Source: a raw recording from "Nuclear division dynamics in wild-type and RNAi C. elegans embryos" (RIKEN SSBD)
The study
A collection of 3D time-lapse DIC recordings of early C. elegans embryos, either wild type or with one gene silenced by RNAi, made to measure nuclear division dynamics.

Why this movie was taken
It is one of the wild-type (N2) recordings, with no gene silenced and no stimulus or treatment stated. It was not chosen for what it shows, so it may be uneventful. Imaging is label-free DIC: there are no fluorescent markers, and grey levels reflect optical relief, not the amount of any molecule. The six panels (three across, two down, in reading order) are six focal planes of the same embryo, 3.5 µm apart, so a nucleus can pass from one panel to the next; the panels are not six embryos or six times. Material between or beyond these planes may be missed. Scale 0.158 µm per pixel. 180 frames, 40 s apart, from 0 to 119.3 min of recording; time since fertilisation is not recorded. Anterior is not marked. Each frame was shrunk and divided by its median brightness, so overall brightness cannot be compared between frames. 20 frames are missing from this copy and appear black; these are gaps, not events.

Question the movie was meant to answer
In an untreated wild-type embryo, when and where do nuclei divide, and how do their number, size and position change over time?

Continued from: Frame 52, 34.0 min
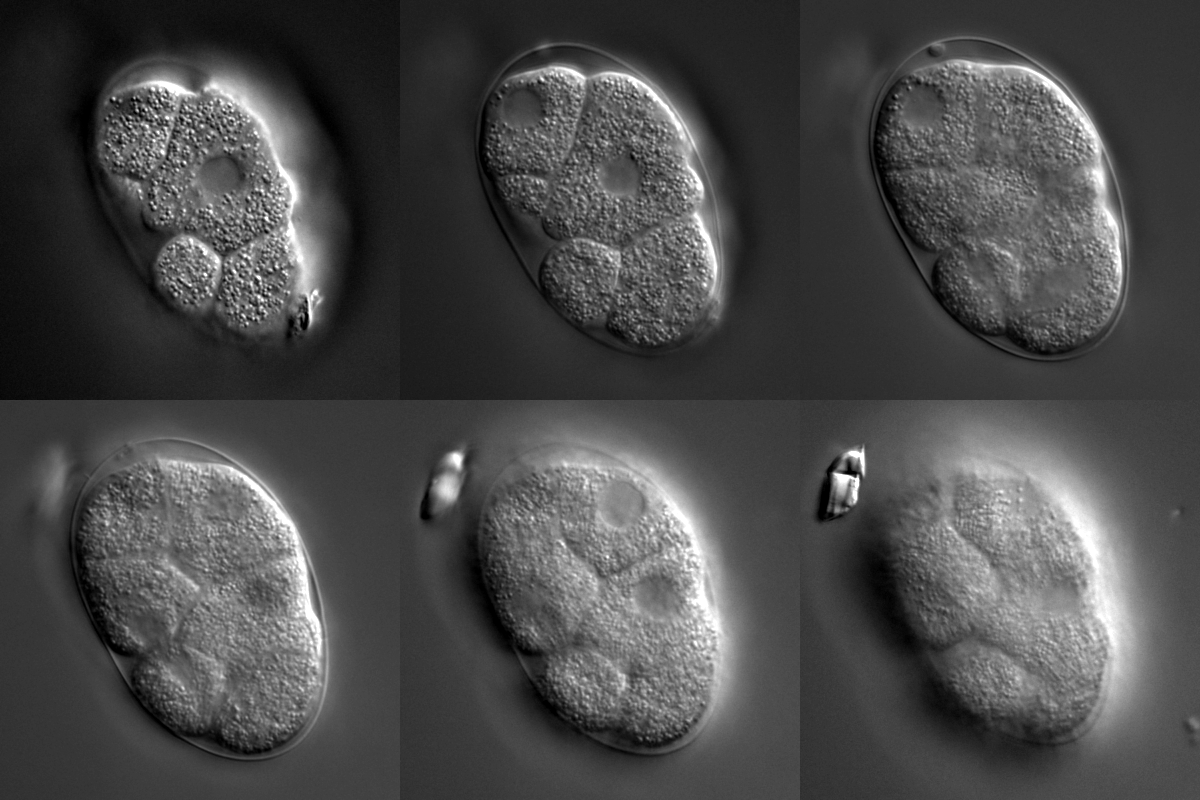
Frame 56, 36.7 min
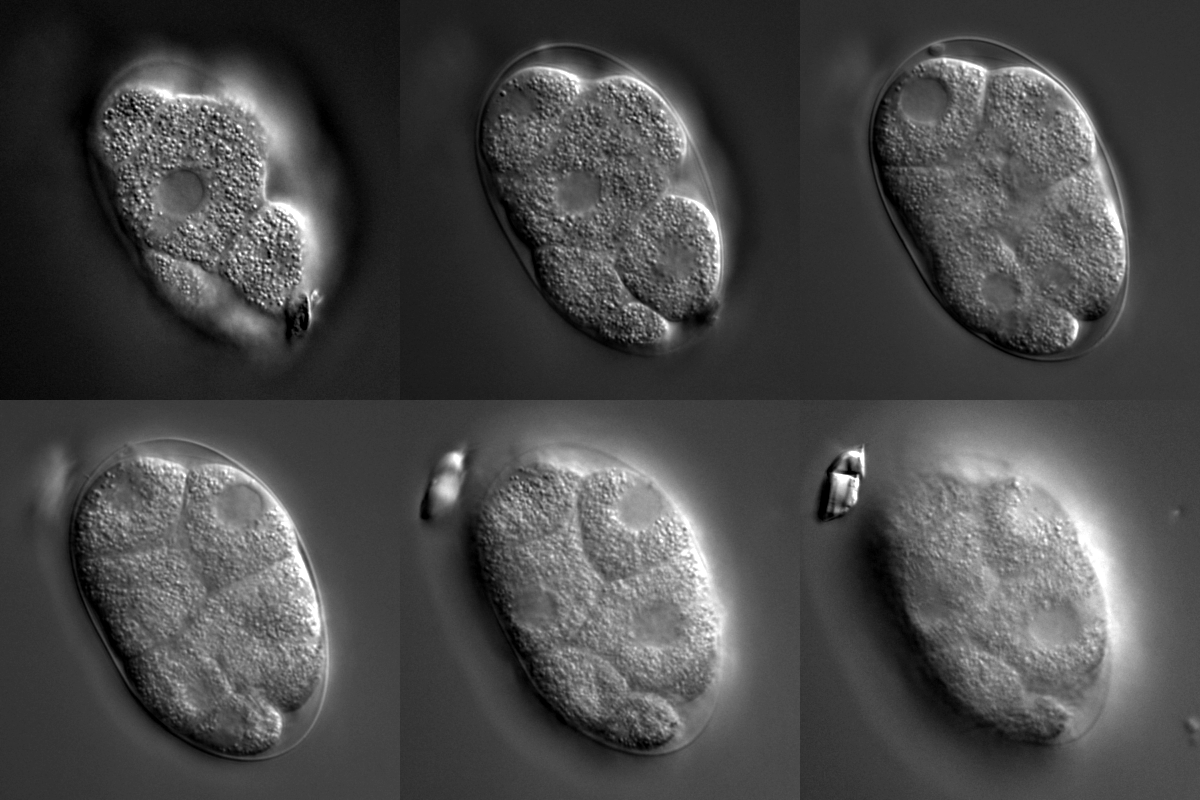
P2 has divided unequally into a larger C and a smaller P3, taking the embryo to eight cells. P2 was unfurrowed at 34.7 min, but by 35.3 min a cleft entered from its posterior side, leaving C dorsal and P3 at the posterior-ventral tip beside E. This confirms that P2 was in mitosis and dividing after EMS; in other embryos, P3 inherits the germline determinants. The boundary is clear in the second plane but less so deeper, so abscission is unproven.

ABpl is also moving, largely on its own: in 2 min its nucleus has swung ventrally by roughly 50° around the embryo's long axis. The nuclei of the other AB cells have shifted by only half a plane or less. ABpl has spread over MS and toward E, which is leaving the outermost plane. A movement this specific to one cell fits the chiral rearrangement, probably driven by cortical actomyosin and ABpl protrusion, though neither is resolved.

The four AB nuclei remain intact in interphase. E's nucleus is now round, and MS's is fainter, so both are probably rebuilding after mitosis.

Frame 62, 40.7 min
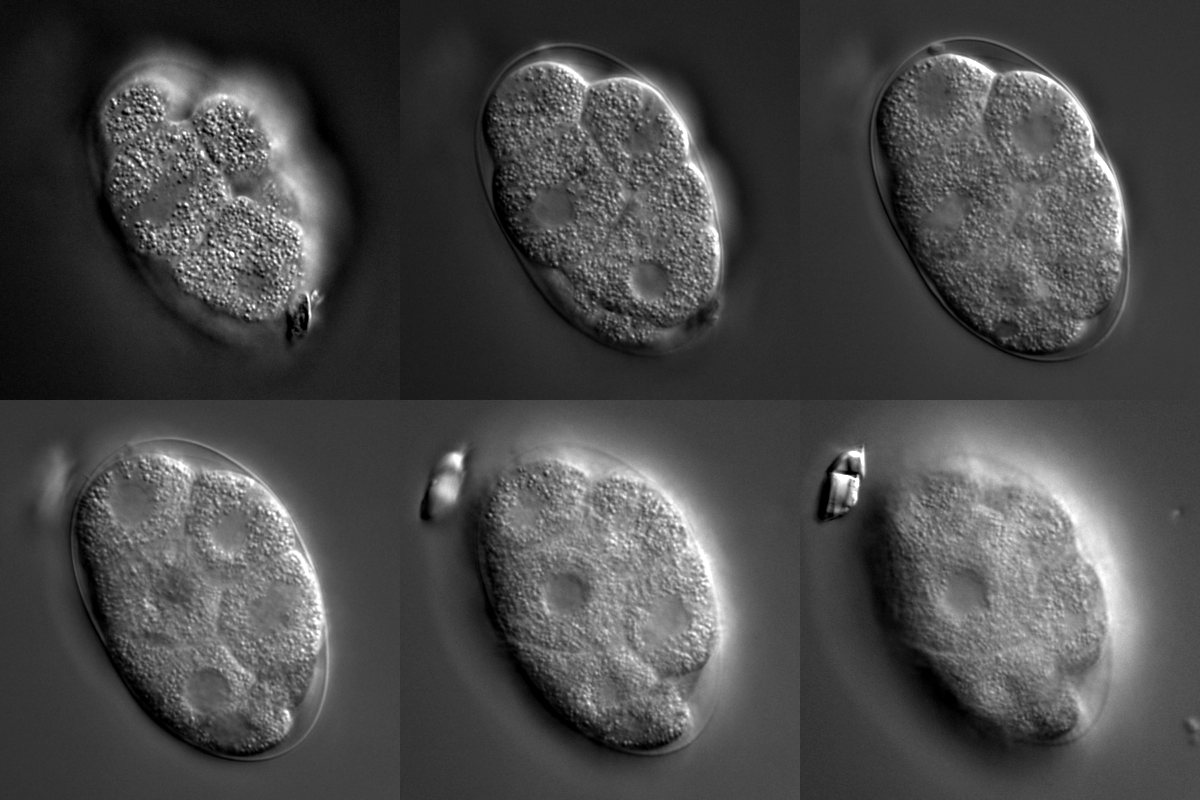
All four AB granddaughters are now entering mitosis nearly together, while MS, E and C stay in interphase. ABal, ABar and ABpl had distinct round nuclei at 39.3 min. By 40.7 min these clear areas, and ABpr's, are blurred or angular and granules crowd their edges, which fits envelope breakdown and early spindle assembly. The AB cells also bulge more separately, probably as mitotic cortical tension rises; no new furrow is evident. MS, E and C nuclei have become sharper and rounder since their births, so lineage asynchrony persists at the eight-cell stage. A flattened smooth area at the posterior tip, beyond E's nucleus, is probably P3's nucleus.

Most cells have meanwhile shifted around the long axis in the same sense, by only about 10–25° up to 39.3 min. ABar's nucleus rose about one plane toward the first plane and C spread across it, while ABal's, E's and MS's nuclei sank by a fraction of a plane. ABpr's moved least. The shell did not visibly turn, so the cell mass is probably turning slightly inside it, dorsal side toward the first plane. Ventral movement of ABpl went much further than this shared turn.

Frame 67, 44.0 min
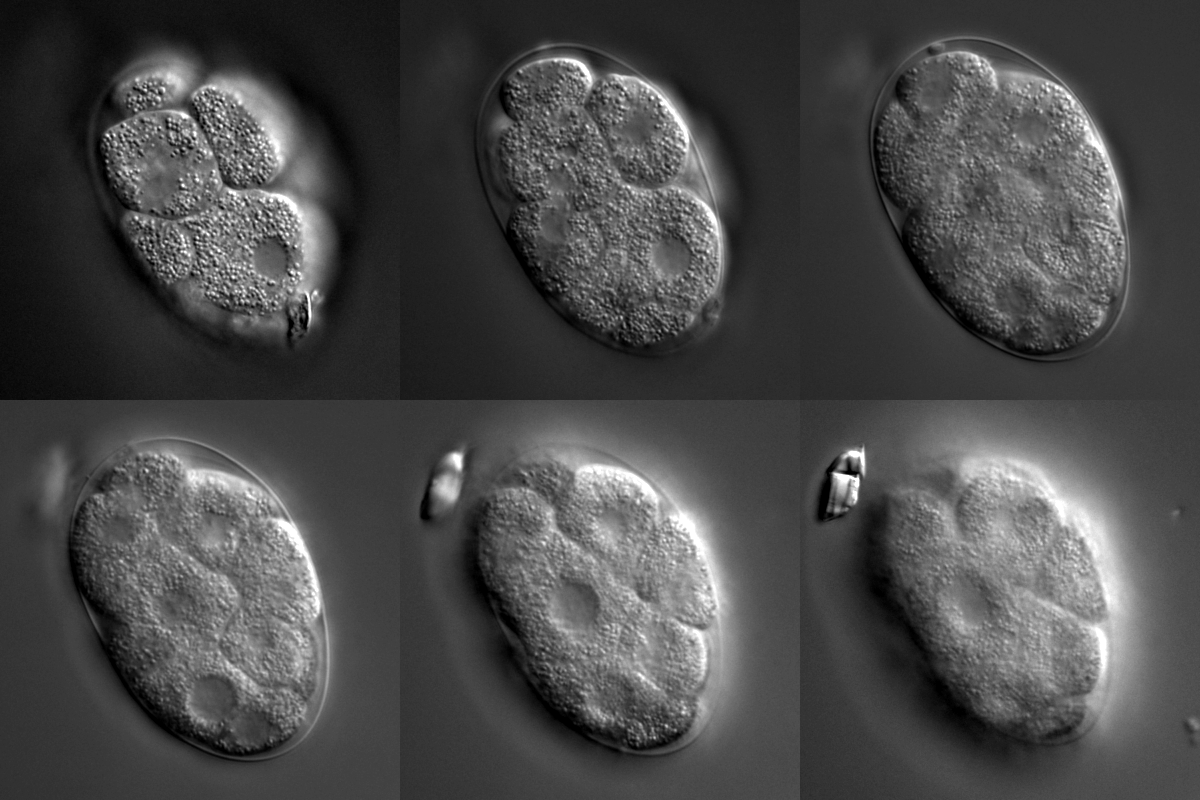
All four AB granddaughters have gone through anaphase and are cleaving almost together, taking the embryo toward twelve cells, while MS, E and C remain in interphase. No new furrow was obvious at 42.0 min, yet by 42.7 min several AB cells had lengthened or become notched. ABpl is clearest: it stretched along the embryo's flank, then a cleft separated two rounded daughters by 43.3 min. In ABpr, a streaky spindle zone became two clear patches, and a boundary now cuts the cell in the two deepest planes. Both cuts fit roughly anterior-posterior spindles. ABal and ABar show rounded daughters at different depths, but their abscission is unproven.

Pale round areas in several AB daughters are probably re-forming nuclei. MS, E and C nuclei stay intact and sharp, so the lineage clocks remain offset; a smaller pale area beside E is probably P3's nucleus.

C's nucleus has moved into the first plane, but MS's has not sunk further, so this need not be a continued turn of the cell mass; pressure from the dividing AB cells could also move C.

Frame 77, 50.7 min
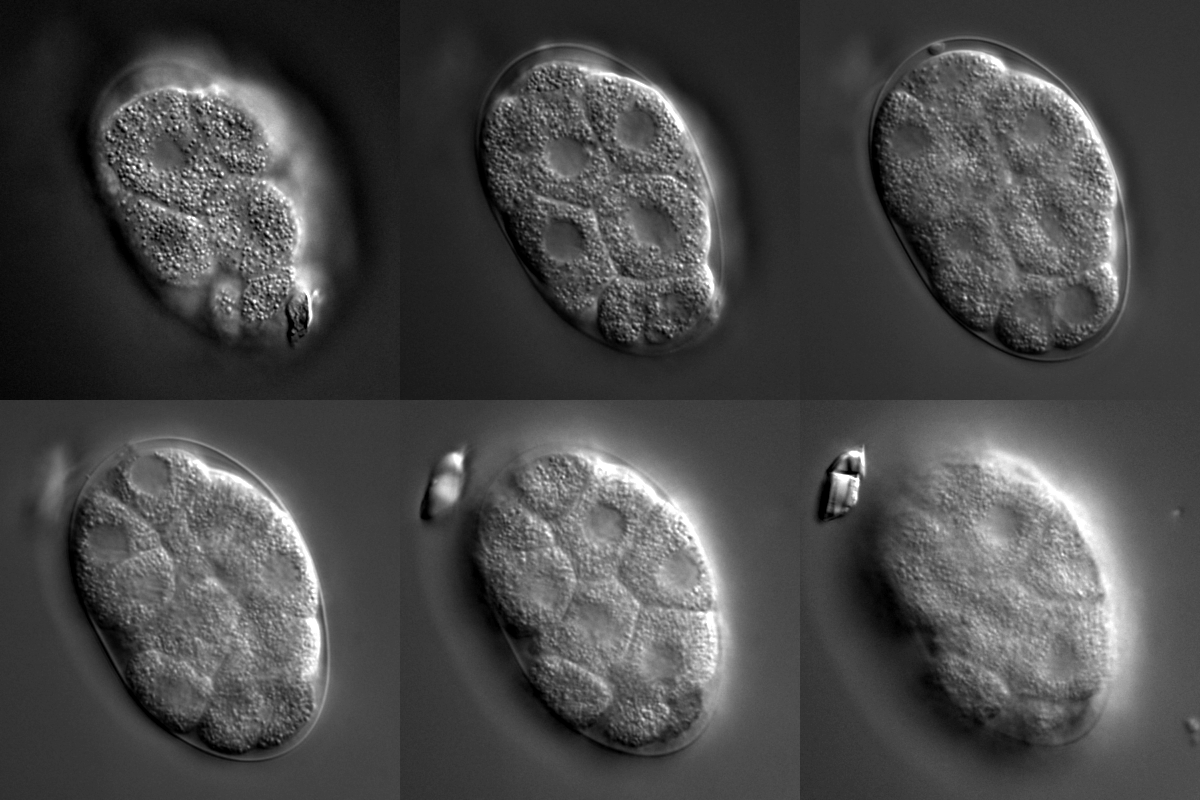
MS and E have now divided while AB's daughters are back in interphase, taking the embryo to about 14 cells. The MS and E nuclei were still visible at 45.3 min. MS's faded first and was gone by 47.3 min, fitting envelope breakdown, and from 48.7 min a boundary separates two cells in its place. E's outline held until about 46.7 min, then gave way to a clear zone stretched toward the posterior tip. By 50.7 min two rounded cells lie at the ends of that zone: probably Ea, pale-centred, and Ep, whose round nucleus now sits right beside P3's. The endoderm precursor thus runs less than two minutes behind its mesodermal sister.

Most AB daughters now have distinct round nuclei, and their anterior clefts have flattened, supporting completed cytokinesis and renewed adhesion.

C's nucleus has become broad and poorly outlined, probably approaching mitosis, but no furrow is evident. P3 still has a sharp intact nucleus in the third plane. The small cell appearing behind C near the outer surface from 47.3 min is probably P3 moving outward, since C's nucleus was intact shortly beforehand; a second small cell beside it at 50.7 min is probably Ep.

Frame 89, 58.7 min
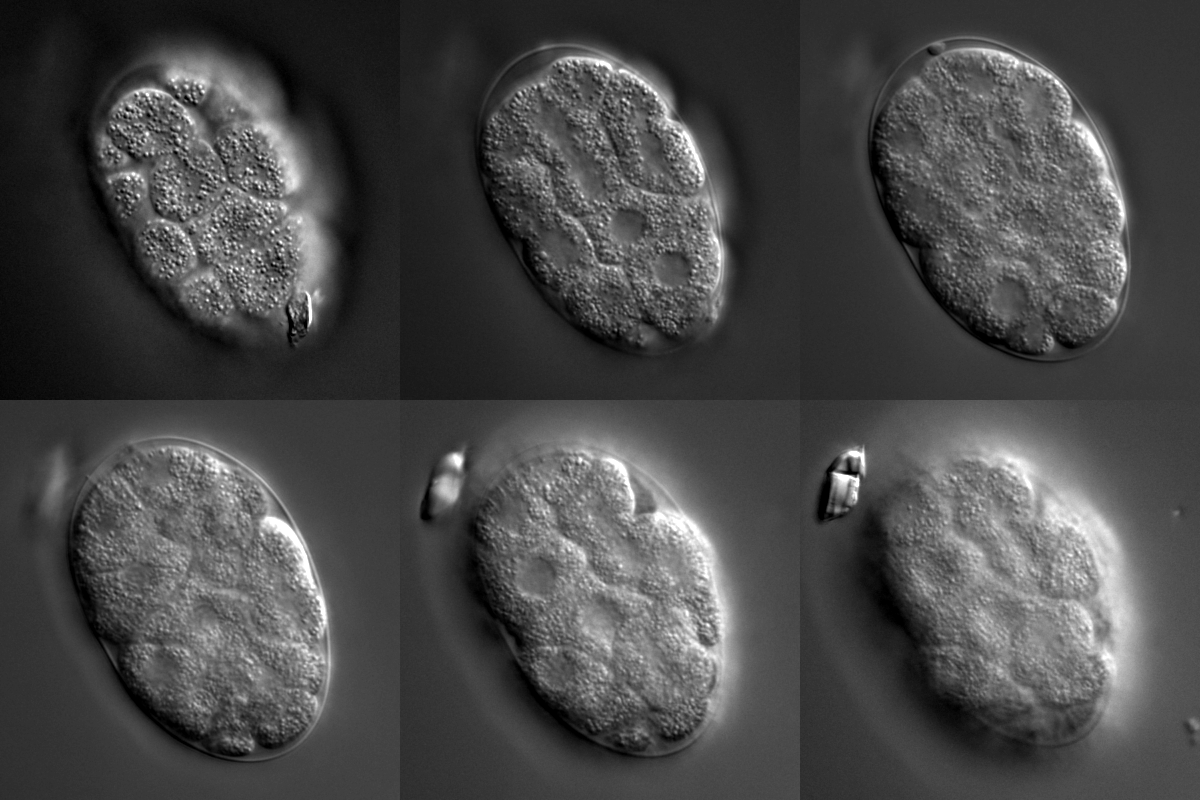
C has divided, a few minutes later AB's eight descendants have begun their next round of mitosis nearly together, and P3 is now cleaving. C stretched by 52.0 min, and a cleft separated two cells by 54.0 min. The sharp round nuclei now lying one behind the other in the second plane are probably Ca and Cp in interphase, from a roughly anterior-posterior spindle; they brought the count to about 15 cells.

The AB nuclei swelled through 56.0 min, then blurred or lengthened by 57.3 min, which fits envelope breakdown. Granule-poor streaks now run along several anterior cells, probably anaphase spindles. New clefts and smaller rounded cells near the outermost plane show that some are cleaving, but all eight cuts are not resolved.

P3's nucleus, sharp at 54.0 min, broadened and lost its outline by about 57 min. Clefts now pinch off a very small cell at the posterior tip, probably P4, from a larger one beside it, probably D. The germline cell has thus divided unequally again, about 23 min after its birth, well after C.

Visible AB furrowing rounds have come about 13, 14 and now 15–16 min apart, suggesting slight cycle lengthening. Distinct deep nuclei, probably in MS and E daughters, remain intact.

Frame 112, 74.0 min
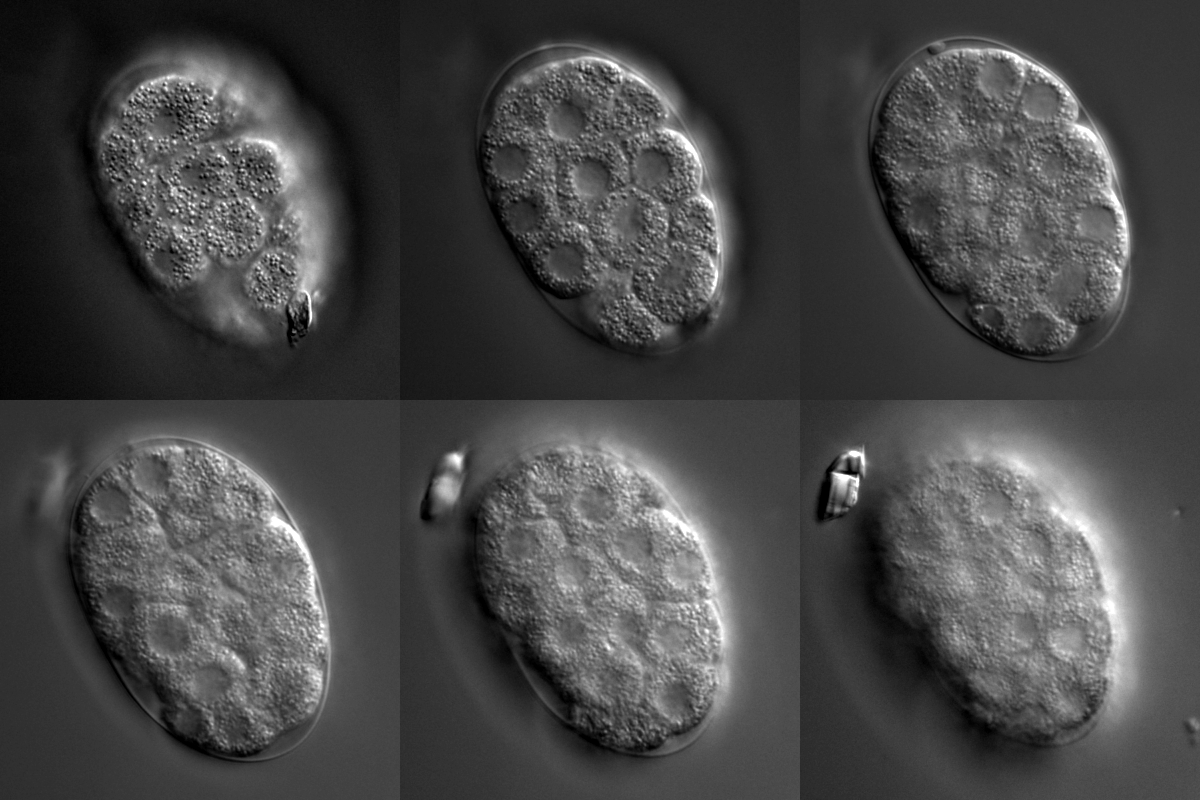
AB's newest descendants have rebuilt their nuclei and remain mostly in a longer interphase, while other lineages keep their own clocks. Small round nuclei fill the anterior and flanks by 64.0 min, and most stay sharp at 74.0 min, about 15 min after the last AB furrows. This strengthens the case for cycle lengthening.

Two deep nuclei, probably those of MSa and MSp, both disappear between 66.0 and 67.3 min, and new rounded boundaries follow by about 68 min, so the MS daughters have divided nearly together, about 18 min after their birth. Ea and Ep instead keep intact nuclei 25 min after theirs. In other embryos these two cells have a cycle of 40–42 min, extended by high WEE-1.1, and are the first to ingress, at the 26-cell stage [PMC4152275].

Ep left the outermost plane by 59.3 min and its nucleus sank from the third to the fourth plane by 62.7 min. The nucleus farther from the posterior tip has shifted slightly anteriorly, and a gap has opened under the shell along the posterior-ventral flank. Gastrulation is probably starting, but apical constriction is not resolved.

Ca and Cp nuclei enlarged through 71.3 min and are now blurred, probably entering mitosis. P3's daughters, P4 and D, have finished separating and each shows a nucleus at the posterior tip, giving roughly 26 cells.

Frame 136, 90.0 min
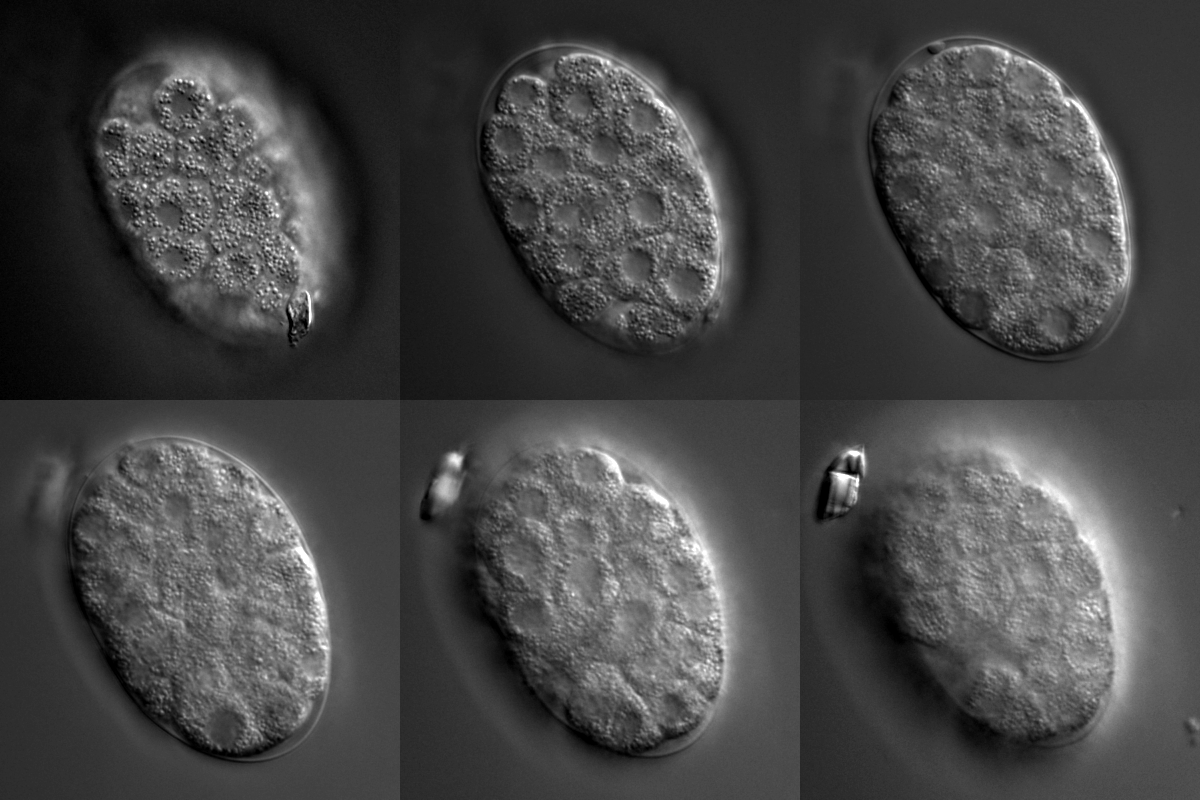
AB's sixteen descendants have completed another division round, and the two E cells have followed, taking the embryo to roughly 44–46 cells if all were included. The AB nuclei were nearly all still distinct at 79.3 min, then faded cell by cell between about 80 and 84 min, while smaller rounded cells with new clefts filled the outer planes. Small round nuclei, about 4 µm across against 5–6 µm in the parents, now show that most daughters are in interphase. This round came about 23–24 min after the last, clearly extending the cycle lengthening. In other *C. elegans* embryos, AB cycles lengthen as cell volume falls [PMC4309120]. Because the embryo does not grow, each division yields smaller cells and nuclei.

Ca and Cp divided first: new boundaries cut both by 76.7 min.

Ea's nucleus stayed round until 85.3 min and was gone by 86.7 min, leaving an elongated clear zone. Ep's followed: a broad granule-poor band replaced it at 88.0–88.7 min, and by 90.0 min a rounded cell and new boundaries stand there. Both have therefore very probably divided, nearly 40 min after their birth and about twice the cycle of MSa and MSp. They did so away from the surface, which supports ingression. The probable P4 and D nuclei persist near the posterior tip.

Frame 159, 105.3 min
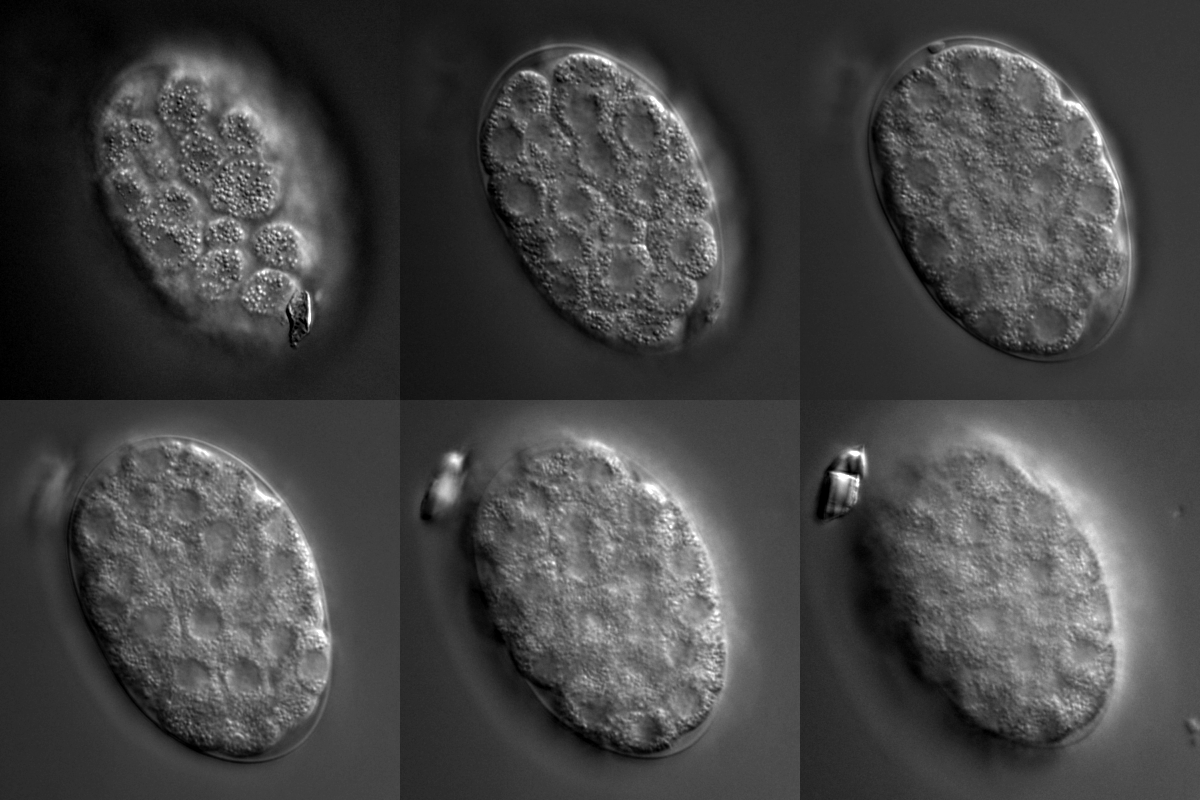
C's descendants have begun dividing and the AB cells are starting to, after divisions in the deep and posterior lineages. Two large nuclei in the posterior-dorsal surface, probably C descendants, enlarged and stayed sharp until about 101 min. One had gone by 102.6 min as its cell rounded up, and smaller cells separated by clefts now fill that area, so C's division there is probably largely done. Farther anterior, a few AB cells are granule-filled without a clear nucleus, or hold elongated clear zones, while most keep round nuclei. AB is therefore entering its next round, about 23–24 min after the last began cleaving.

In the fifth plane, a large central clear area faded by 92.6 min and boundaries appeared there by 95.3 min, probably an MS descendant dividing. At the posterior tip, D's probable nucleus held until 94.0 min and was gone by 96 min, and by 96.7 min a cleft had split the cells there, so D has probably divided, about 37 min after its birth.

Four round nuclei now lie as two pairs in the posterior interior of the fourth plane. They appear where Ea and Ep divided, some first seen in the third plane and then sinking, so they are probably the four E granddaughters. Their position under the surface layer supports ingression of the endoderm.

